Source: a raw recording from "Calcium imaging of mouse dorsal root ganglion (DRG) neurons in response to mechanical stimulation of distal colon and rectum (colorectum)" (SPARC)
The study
The authors remove mouse colorectum with its spinal nerves and dorsal root ganglia (DRGs) still attached, keep them in 32–34°C Krebs solution, and image whole ganglia while stimulating the colorectum mechanically, then chemically, to characterise colorectal sensory neurons and map where they lie.

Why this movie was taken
It is one of many recordings across ganglia, mice and stimuli, not chosen for its content. It shows a live L6 DRG from mouse 20200608 (female, 19.5 weeks, zymosan group). VGLUT2 sensory neurons express the calcium sensor GCaMP6f (brighter when calcium rises). The file name suggests graded colorectal distension (15 to 60 mmHg); onset times are not recorded. Only a small share of the neurons serve the colon. Top: widefield fluorescence, reduced in size. Bottom: same field, aligned, each spot's rise over its baseline relative to its surroundings (black none, white 6%), lightly smoothed; it hides field-wide changes, and focus shifts, movement, drifting debris or dust on the optics can light it up. 175 frames, one in 12 of 2100 kept, so brief events can be missed; 0 to about 35 s, timed from this mouse's other recordings. Scale not recorded.

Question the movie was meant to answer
Do any neurons in this ganglion change calcium during the stimulus, and if so, which and when?

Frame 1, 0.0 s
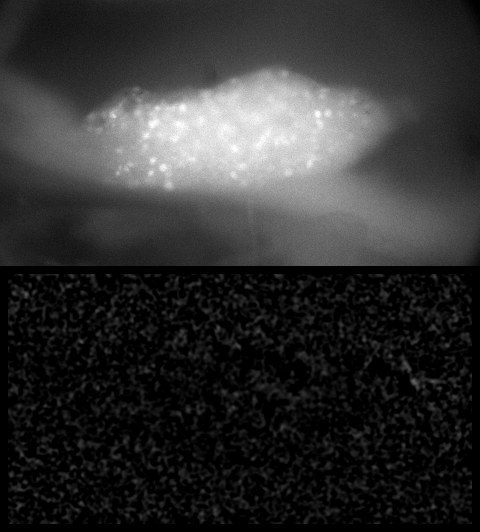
This L6 dorsal root ganglion is resting, with no neuron yet showing a distinct calcium rise. It houses the cell bodies of pseudounipolar sensory neurons, each of which sends one axon branch to the periphery and another toward the spinal cord; the paler nerve tissue continuous with the ganglion's ends carries these fibres. Only a few of these neurons are expected to innervate the colorectum.

When distension stretches the gut wall, mechanically gated channels in the endings of those afferents should depolarise them and start action potentials. Spikes that invade the soma open voltage-gated calcium channels, and calcium binding makes GCaMP6f brighter. Graded pressure can therefore separate low- from high-threshold afferents, and the zymosan treatment was probably meant to sensitise them.

Many round somata already stand out, crowded near one end of the ganglion and scattered elsewhere, over a glow from deeper, out-of-focus cells. That standing brightness may reflect GCaMP6f expression, resting calcium or depth, so it does not identify active or colonic neurons. The rise map holds only fine noise, plus a faint streak along the tissue edge at the opposite end, which fits slight movement better than a firing soma.

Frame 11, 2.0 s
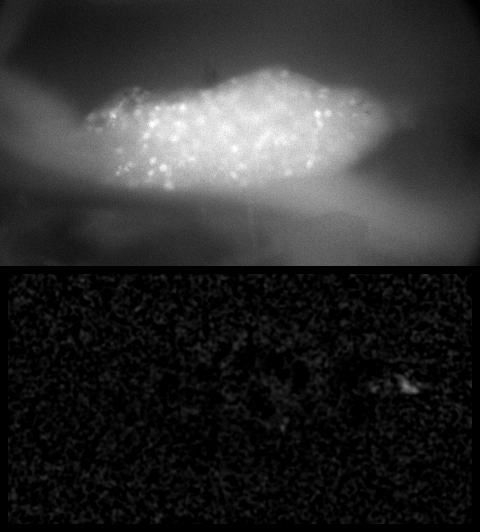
No neuron has yet given a convincing calcium response; the ganglion still looks at rest. The one clear change is in the wisp of loose tissue just beyond its tapered end, where the rise map's earlier streak fades around 1.4 s, then returns by 2.0 s as a brighter, more compact patch. The wisp itself looks slightly altered in the fluorescence image, so it is probably connective tissue or a fibre strand shifting in the bath.

A spiking soma should instead brighten as a rounded spot fixed on one cell body, rising quickly and decaying over about a second or more as calcium is buffered and extruded. A weaker patch at the ganglion's nearby margin comes and goes, and a faint speck inside the ganglion barely exceeds noise; neither qualifies yet. Distension may not have begun, or colonic afferents here may be below threshold, too few or too deep to see.

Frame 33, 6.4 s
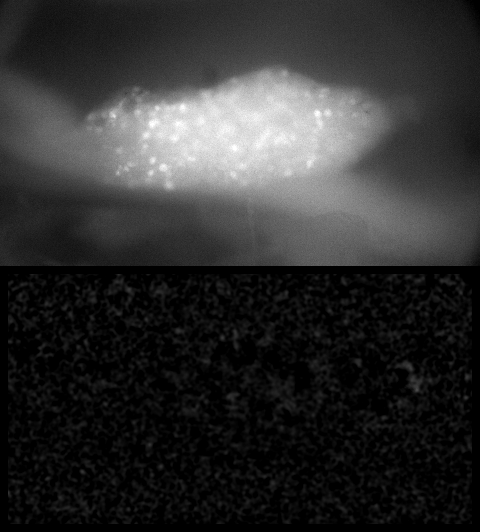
The ganglion's neurons still give no convincing calcium response. The somata keep their standing brightness, and none develops a rounded rise that outlasts the frame-to-frame flicker.

The strongest signal stays in the loose tissue beyond the tapered end. It flares at 4.2 s, drops sharply by 5.0 s, partly returns at 5.6 s, and by 6.4 s is a faint, bent band. A soma could dim about that fast, but its signal should keep the outline of one cell. This one is elongated, changes shape and lies outside the cell-body mass, so the strand is probably swaying, perhaps in the perfusion flow. Because the somata do not shift with it, the flare is poor evidence that distension has begun.

The faint speck inside the ganglion, near its nerve-side margin, recurs at the same place in several frames but barely clears the noise. It could be a weakly active neuron or a small baseline offset; without a clear rise and decay, it cannot be called a response.

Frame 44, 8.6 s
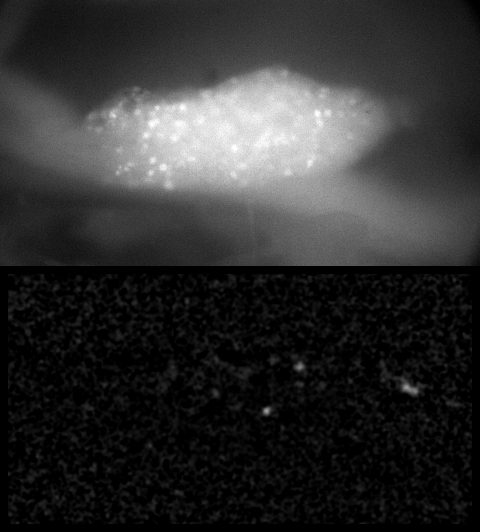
At least one sensory neuron has now raised its calcium, the first convincing response in this ganglion. Deep in the cell-body mass, a compact spot the size of one soma is absent at 6.4 s, present by 6.8 s, near its peak by 7.2–7.6 s and only slightly weaker at 8.6 s. GCaMP6f normally decays within about a second or so of a brief burst, so nearly two seconds of elevated signal suggests that spikes keep invading the soma and opening its calcium channels, though slow calcium clearance could contribute.

A second, probable neuron nearer the opposite margin from the nerve rises more gradually, faint at 7.6 s and clearer from 7.8 to 8.6 s. The stagger could mean a higher pressure threshold or weaker firing. Distension is a plausible trigger, but spontaneous firing is possible after zymosan. Fainter patches elsewhere at 8.6 s remain unproven, and the loose strand still flickers independently.

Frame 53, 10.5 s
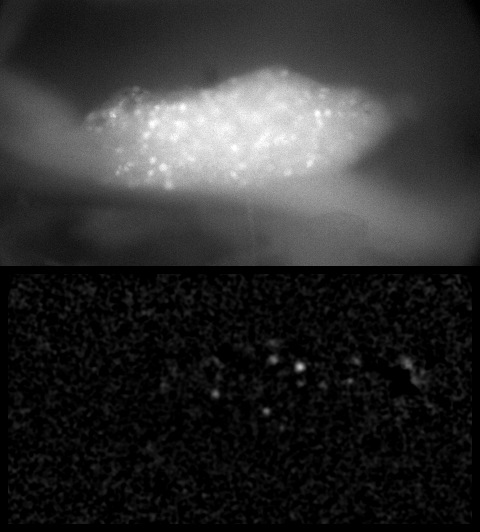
The ganglion is now recruiting a small group of sensory neurons, each on its own time course. The neuron called probable at 8.6 s is confirmed: its calcium keeps climbing, matches the first responder by about 8.9 s, is clearly the strongest signal after that and stays high to 10.5 s, which fits continued firing. The first responder declines gradually over the same interval, so its firing has probably slowed or stopped while calcium is cleared.

A third soma, near the same margin, strengthens from 8.9 s to a plateau at about 9.7–10.1 s. A close neighbour of the strongest cell, on its inner side, rises at 9.3 s and peaks near 9.7–9.9 s. It is weaker by 10.5 s but still clearly raised, so it is waning over a second or more rather than ending a single short burst. Another soma, deeper in the mass toward the crowded end, brightens more slowly.

Clustered onsets in separate, fixed somata make a shared stimulus such as distension likelier than chance spontaneous firing. The different timings could reflect different thresholds or adaptation. Faint spots toward the tapered end remain uncertain, and the strand beyond it is still shifting.

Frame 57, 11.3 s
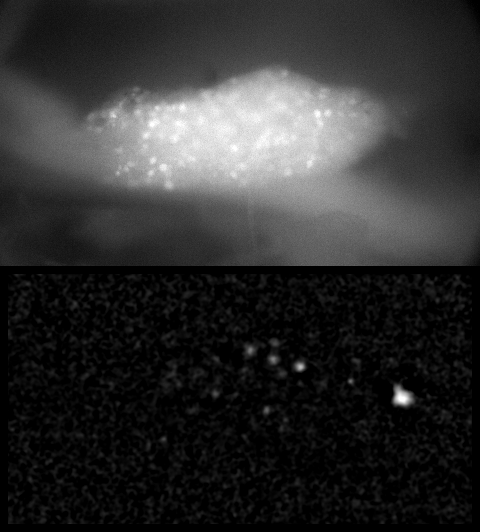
The ganglion's response is at its fullest so far: one more sensory neuron joins while others only begin to recover. The newcomer lies near the margin opposite the nerve, on the crowded-end side of the third responder. Its calcium rise is barely detectable at 10.7 s and a distinct soma-sized spot by 11.1–11.3 s. A faint spot beside the third responder, closer to the margin, persists and may be another weakly active cell, and a small spot toward the tapered end has been slowly gaining.

The strongest neuron eases only slightly and the third holds its level, which fits continued spiking. The slow riser toward the crowded end weakens by about a quarter from 10.7 s but stays raised at 11.3 s, and the first responder keeps fading gradually. If distension is the shared drive, this mix could reflect sustained and adapting afferents, or new thresholds being crossed as pressure rises; without a pressure trace, these cannot be separated.

The intense patch flaring at 11.3 s is the loose strand, which visibly swings into a new position beyond the tapered end, not a firing soma.

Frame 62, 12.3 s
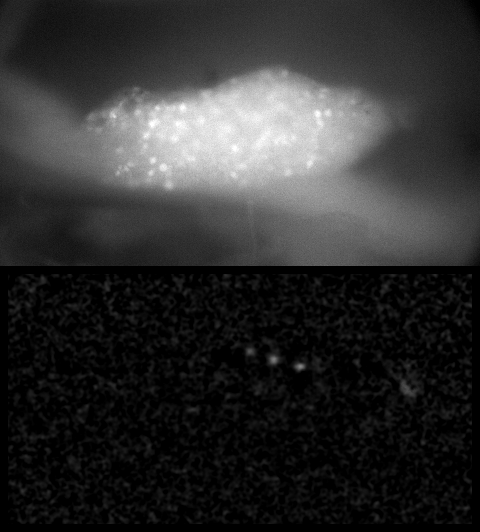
The ganglion's first wave ends, and its response narrows to three sensory neurons spaced along the margin opposite the nerve. Between about 11.4 and 12.1 s the first responder, the slow riser toward the crowded end, the inner neighbour of the strongest cell and the small spot toward the tapered end all fall toward the noise. Cells this far apart rarely adapt at the same moment, so a shared drive has probably dropped, about five seconds after the first onset; colorectal distension in five-second steps is a published protocol (PMC6513768) that would look like this.

The third responder holds its calcium almost unchanged through 12.3 s, which suggests that spikes keep reaching its soma. The strongest cell declines gradually until the two are about equal, and the newcomer, highest at 11.3–11.5 s, fades slowly without disappearing; their firing has probably slowed while calcium is cleared. No new neuron joins.

The loose strand's flare collapses between 11.5 and 11.7 s, and the ganglion shifts very slightly. Somata that never responded keep their standing brightness, so general defocus explains the shared fall poorly, though the faint spot beside the third responder stays doubtful.

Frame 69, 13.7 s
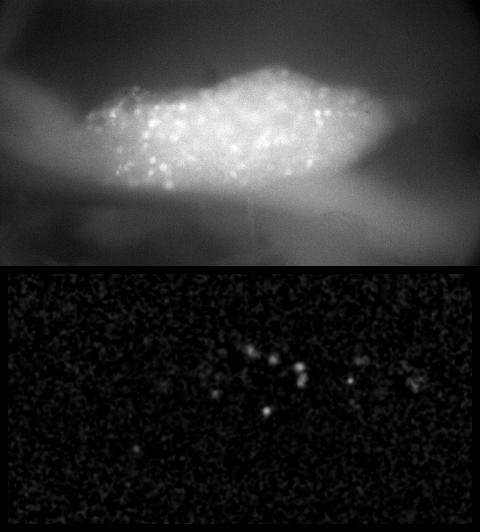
The ganglion has entered a second wave of recruitment, mostly by neurons that answered in the first. Deep in the cell-body mass, the first responder returns at exactly its earlier position by 13.3 s and climbs to become one of the strongest signals by 13.7 s. The previously strongest cell, which had sunk to a low at about 13.1 s, rises again, and its inner neighbour rejoins by 13.5 s. The slow riser toward the crowded end also comes back, as does the small spot toward the tapered end, at the place where it appeared before, which makes a neuron there likelier. The newcomer strengthens too, while the third responder stays nearly level.

Cells regaining calcium must be firing anew, so the earlier decline was not the end of the response. Nearly simultaneous return, about 6.5 s after the first onset, fits a second distension step, though unproven without a pressure trace.

A small soma at the crowded end, near the nerve side, behaves differently: faint at 12.7 s, clear by 12.9–13.3 s and already fading at 13.7 s. It starts before the others, so it may be firing spontaneously.

The strand weakens meanwhile, arguing against shared movement. Diffuse patches toward the tapered end remain uncertain.

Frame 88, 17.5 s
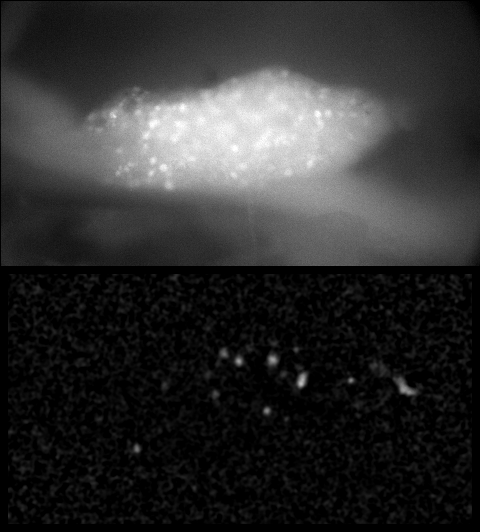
The ganglion's second wave broadens, then hands over between sensory neurons rather than ending together. Two more somata join on the crowded-end side of the earlier newcomer: the outermost is clear by 14.3 s, and the other, between it and the newcomer, emerges from about 14.9 s and strengthens to 16.3 s. Both persist at 17.5 s, while that newcomer fades almost completely.

The formerly strongest soma and its inner neighbour now separate clearly into two cells. The former loses its signal steadily from about 14.5 to 16.7 s, but its inner neighbour stays among the brightest, so it probably keeps firing. The third responder dips slightly and recovers, suggesting renewed spiking, whereas the first responder, deep in the mass, peaks near 14.3–14.9 s and declines slowly. Such differences fit a mix of adapting and sustained afferents, although changing pressure could contribute.

The crowded-end soma was not a brief burst: its signal returns and persists to 17.5 s. The small spot toward the tapered end also stays raised. The strand's late flare brings no matching rise across these cells, so movement alone explains their staggered responses poorly.

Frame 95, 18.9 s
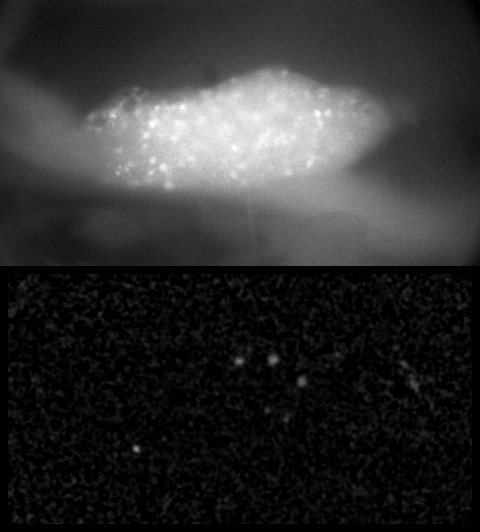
The ganglion's second wave is subsiding, leaving four sensory neurons with clearly raised calcium. The soma at the crowded end holds its level as a sharp spot. Near the margin opposite the nerve, the third responder and its nearest bright neighbour weaken only modestly, which suggests continued spiking, though slow calcium clearance could contribute.

The inner neighbour of the formerly strongest cell was the brightest soma but drops clearly between 18.1 and 18.5 s, then keeps fading. Over the same second the first responder sinks almost into the noise, the slow riser fades, and the small spot toward the tapered end disappears; the outermost margin soma had begun its fall earlier, from about 17.3 s. So many separate cells falling together, about five seconds after this wave began, fits the end of a shared drive such as a pressure step better than separate adaptation.

The loose strand flares to a peak at 18.1 s and collapses by 18.5 s, at the moment of this fall. Somata that never responded do not dim, so defocus is not needed to explain the losses; the strand may simply be tugged as the same drive ends. A faint spot beside the deep soma at 18.7–18.9 s is not yet convincing recruitment.

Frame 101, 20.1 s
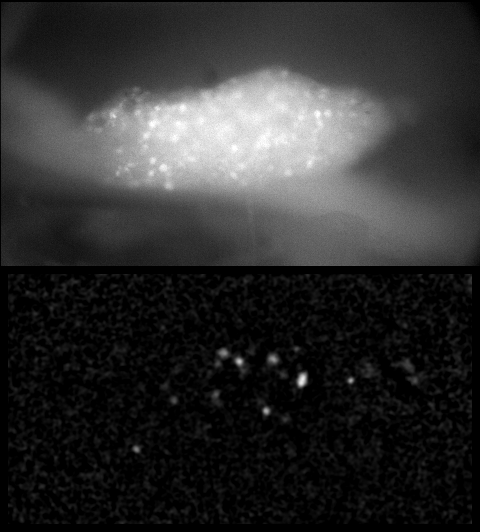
The ganglion has entered a third wave of recruitment, roughly six and a half seconds after the second began. The inner neighbour of the formerly strongest cell leads: its signal strengthens from 19.5 s, and by 20.1 s it is the brightest and elongated toward the margin. The formerly strongest soma itself stays near background, so it has not resumed firing; the elongation more probably marks another soma lying between the two and now joining.

The first responder, deep in the mass, returns by 19.7 s and climbs. The third responder's bright neighbour on the crowded-end side strengthens by 19.9 s, and the outermost margin soma returns. The small spot toward the tapered end reappears at 19.7 s for the third time at one place, making a neuron there likely.

The third responder stays nearly level and the crowded-end soma weakens, while the strand flares near 19.5 s and then fades. These divergent courses argue against one shared movement. Stepped distension would explain the repeated waves well; rhythmic colorectal contraction is another possibility, less likely if the bath held nifedipine as in the published preparation (PMC6513768).

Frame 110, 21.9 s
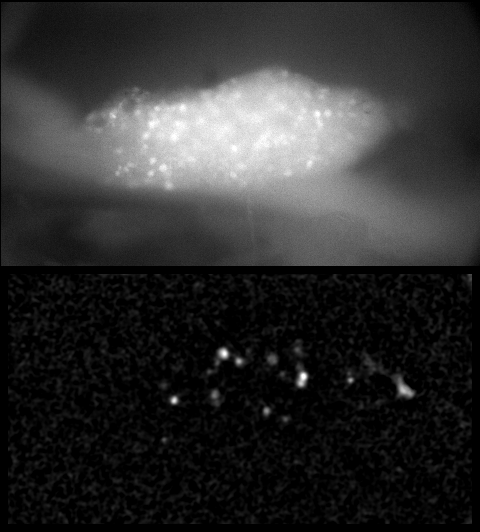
The ganglion's third wave is still recruiting and handing over between sensory neurons. A soma midway across the cell-body mass, toward the crowded end, is faint at 20.1 s, clear by 20.5 s and among the brighter cells by 21.3 s. It lies several soma-widths nearer the crowded end than the slow riser, which is separately active, and it stayed silent through the first two waves, so it is a new neuron; a higher threshold would explain its late entry. The outermost margin soma also climbs steadily and is one of the strongest by 21.3–21.9 s.

The elongated signal resolves into a touching pair by 21.7 s: the inner neighbour of the formerly strongest cell and a soma just outward of it. The formerly strongest cell, farther toward the margin, gives only a weak signal. Both members of the pair probably keep firing. The third responder dims, the first responder weakens slightly, and the crowded-end soma fades out by about 21.5 s; having begun before the second wave and ended in mid-wave, it does not follow the shared rhythm. The strand flares at 20.9 s, weakens, then flares again at 21.9 s, a pattern the two climbing somata do not follow.

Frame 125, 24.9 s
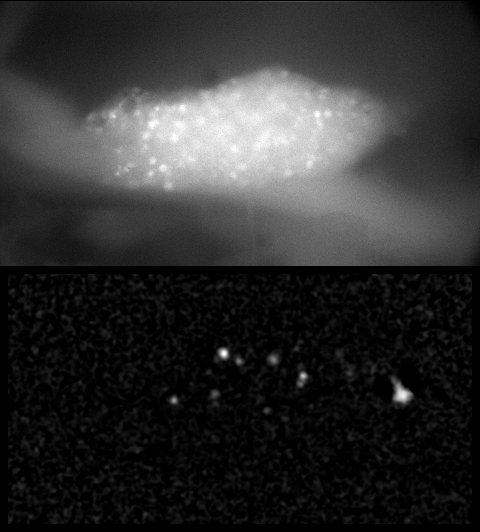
The ganglion's third wave has settled into sustained activity without clear new recruitment, then begins to end. The outermost margin soma keeps its calcium high through 24.9 s, over three seconds after becoming one of the strongest cells, which fits continued spiking and strengthens its case as a real responder. The touching pair stays bright to about 24.1 s, then dims while remaining resolved as two cells. The midway soma and the deep cells fade more gradually, probably as firing slows and calcium is cleared. The third responder, dim at 21.9 s, regains some signal by 23.9 s, so it may be firing again.

The loose strand almost disappears from 23.3 to 23.9 s while these somata stay lit, so its swaying does not create their signals. It flares again from 24.3–24.5 s, as the pair weakens and the small spot toward the tapered end, bright since 19.7 s, falls away. That turn comes about five seconds after the wave began, as in the two waves before, so a shared drive has probably dropped. Somata that never responded do not dim with them, which makes general defocus an unlikely cause.

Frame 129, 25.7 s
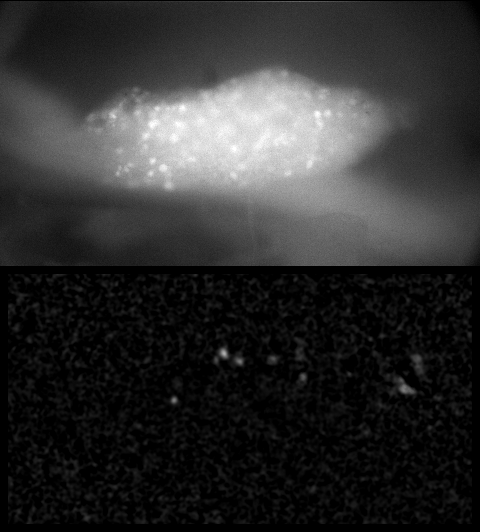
The ganglion's third wave is subsiding, with no convincing new recruitment, and most of its neurons decline together, though at different rates. The first responder and the slow riser, already weak, sink into or near the noise by about 25.3–25.7 s. The touching pair dims steadily until only its outer member is clear at 25.7 s, and the outermost margin soma finally declines but remains the brightest cell. These falls fit slowed or stopped firing, after a shared loss of drive, while calcium is pumped out and sequestered.

The soma beside the outermost one, toward the tapered end, nearly holds its level, so its spiking probably continues. The midway soma loses about half of its earlier signal but is still clear.

The strand's flare collapses and splits after 25.3 s, later than the cells began fading, so movement cannot easily explain the whole decline. A faint, elongated patch between the pair and the margin at 25.5–25.7 s does not resemble a single soma and remains unproven.

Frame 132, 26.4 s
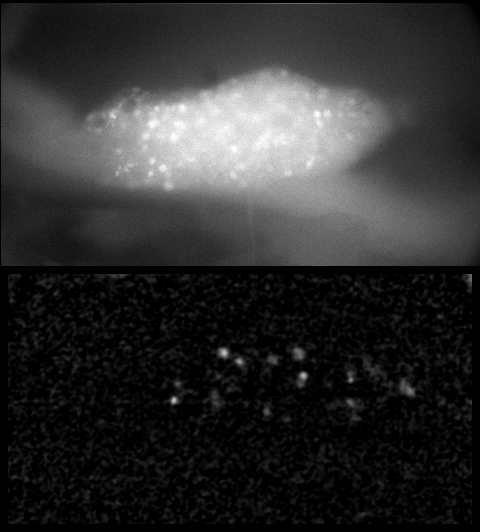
The ganglion is entering a fourth wave of recruitment, about six and a half seconds after the third began. The touching pair barely changes until 26.1 s, then brightens sharply by 26.4 s as its second member reappears, which fits renewed spiking. The midway soma also strengthens, while the outermost margin soma and its neighbour rise only slightly so far. The first responder, deep in the mass, and the small spot toward the tapered end reappear at 26.4 s at their positions in the earlier waves.

The doubtful patch between the touching pair and the margin opposite the nerve tightens into a rounded, cell-sized spot by 25.9–26.1 s and stays fixed; it could be a neuron beginning to fire.

Onsets near 6.6, 13, 19.5 and 26 s point to a regular repeating drive. Four five-second distension steps, a published protocol (PMC6513768), would fit; rhythmic colorectal contraction is the weaker alternative.

The whole ganglion shifts slightly at 26.4 s, so movement could light the faintest patches and exaggerate the pair's jump; persistence over the next second would strengthen the case for firing.

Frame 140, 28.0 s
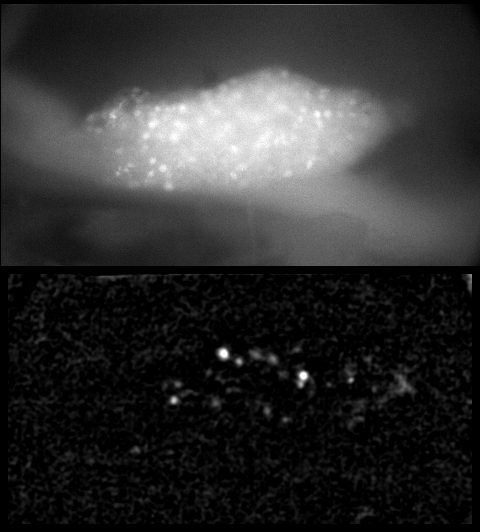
The ganglion's fourth wave is led by two strongly responding neurons, with several others active beside them. The outermost margin soma climbs from about 26.4 s and by 27.0–27.2 s is at or near the top of the 6% rise scale, where it stays to 28.0 s. The outer member of the touching pair strengthens and holds too, while its inner partner peaks near 27.0 s and then stays almost level. The midway soma is also strong throughout, and the soma beside the outermost one keeps a steady, weaker signal. Continued firing is likely in all of these.

The spot between the pair and the margin peaks near 26.4–26.6 s and fades to a thin streak, so my reading of it as a neuron starting to fire now looks doubtful. The small spot toward the tapered end persists, favouring a real neuron. The first responder peaks around 27.0–27.4 s, then weakens.

Curved edges beside the pair by 27.8 s indicate slight tissue movement. An elongated patch along the margin, next to the third responder, grows where a signal appeared in the second wave, so it may be the same cell firing again. The two brightest somata rose before the movement and stayed compact, so movement explains them poorly.

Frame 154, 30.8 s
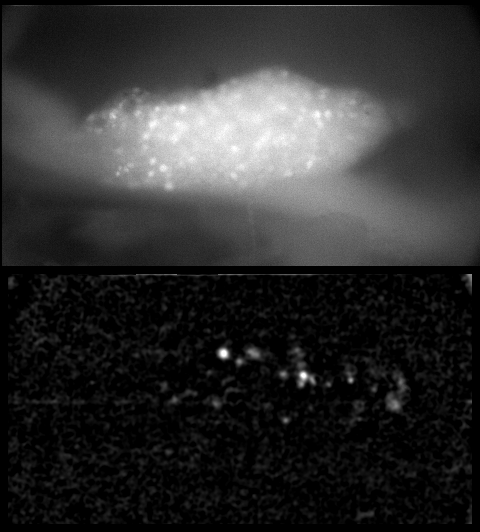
The fourth wave has passed into a sustained but waning phase, with no convincing new burst of recruitment. The outermost margin soma holds its level, and the outer member of the touching pair remains the other strongest signal, weakening by about a quarter, mainly from 30 s; both probably kept firing for most of this interval. The midway soma fades from 28.4 s to less than half its strength by 30.8 s, and the first responder is lost by about 30.4 s, consistent with reduced spiking and calcium clearance.

The third responder, raised almost continuously since about 9 s, finally sinks between 29.0 and 30.6 s. It falls while several other cells stay bright, so adaptation in that cell fits better than loss of the drive. The patch beside it on the crowded-end side separates from it and persists to 30.8 s, making it a probable neuron.

A small lobe beside the pair holds from 29.0 s, but it grew from the earlier curved edge and borders a steadily bright soma, so movement remains likely. The strand nearly vanishes by 29.8 s without dimming the two brightest somata, again supporting genuine calcium signals there.

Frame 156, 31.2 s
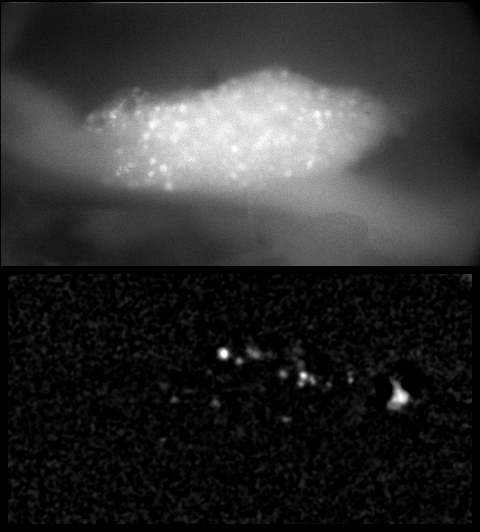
The ganglion's fourth wave continues to wane, with no new sensory neuron recruited. The outermost margin soma remains the strongest neuronal signal and barely changes, so its spikes probably still arrive often enough to offset calcium clearance. The outer member of the touching pair dims a little further while its weaker neighbours hold roughly steady, which fits slowing discharge in that cell rather than a shared loss of drive. The small spot toward the tapered end and a faint deep spot also weaken slightly, but 0.4 s is too short to tell recovery from flicker.

The one abrupt event is mechanical: the loose strand flares by 31.0 s and changes to a pointed, flared shape by 31.2 s as the wisp beyond the tapered end shifts. The bright somata neither jump nor change shape with it, so it does not mark a fifth wave.

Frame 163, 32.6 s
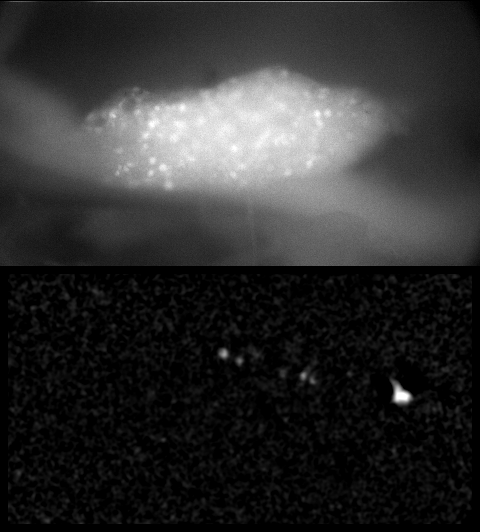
The ganglion's fourth wave is now clearly subsiding, with no new neuron recruited. The outermost margin soma, which held high for over four seconds, eases slightly to 31.8 s and is distinctly dimmer by 32.2–32.6 s, so its spiking has probably slowed or stopped and calcium clearance now outpaces entry. The outer member of the touching pair fades over the same interval, its inner partner almost disappears, and the faint deep spots, margin patch and small spot toward the tapered end sink to or near the noise. The outermost soma's weaker neighbour declines too, but more slowly.

This broad decline, beginning about five seconds after the wave's onset, fits falling drive better than cells adapting separately. The strand flares again, strongly from 31.8–32.2 s, and the tissue shifts slightly. That movement probably explains why the pair turns streaky by 32.6 s, as the lobe beside it remains lit while the true inner partner fades; it could also exaggerate some of the losses.

A strictly repeating rhythm would bring a fifth wave about now, but none has started. If the drive was the published four-step distension (PMC6513768), the fourth step was the last and none would be expected.

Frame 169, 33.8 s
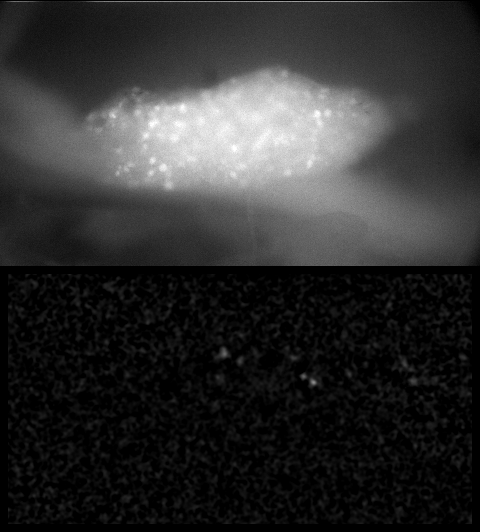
The ganglion's fourth wave has almost run out, and no fifth begins near 32.5–33 s. The outermost margin soma and its neighbour toward the tapered end keep dimming and are weak by 33.8 s, which fits reduced spiking in both as calcium is cleared.

Where the touching pair lay, two compact spots stand out from 33.2 s, but only one belongs to it. The outer member weakens steadily, and its inner partner has vanished by about 33.4 s. The second, now brighter spot lies more than a soma's width from that partner, at the lobe that grew beside the pair during the fourth wave, against a steadily bright soma. A slight displacement of that bright cell could produce it, so it is poor evidence of renewed firing. The small spot toward the tapered end is at or near the noise.

The loose strand's flare collapses after 33.0 s without a matching drop in these cells. The absence of a fifth wave fits a finite series of four distension steps as well as it fits an irregular or subsiding internal rhythm, and it argues against a strictly continuing one.

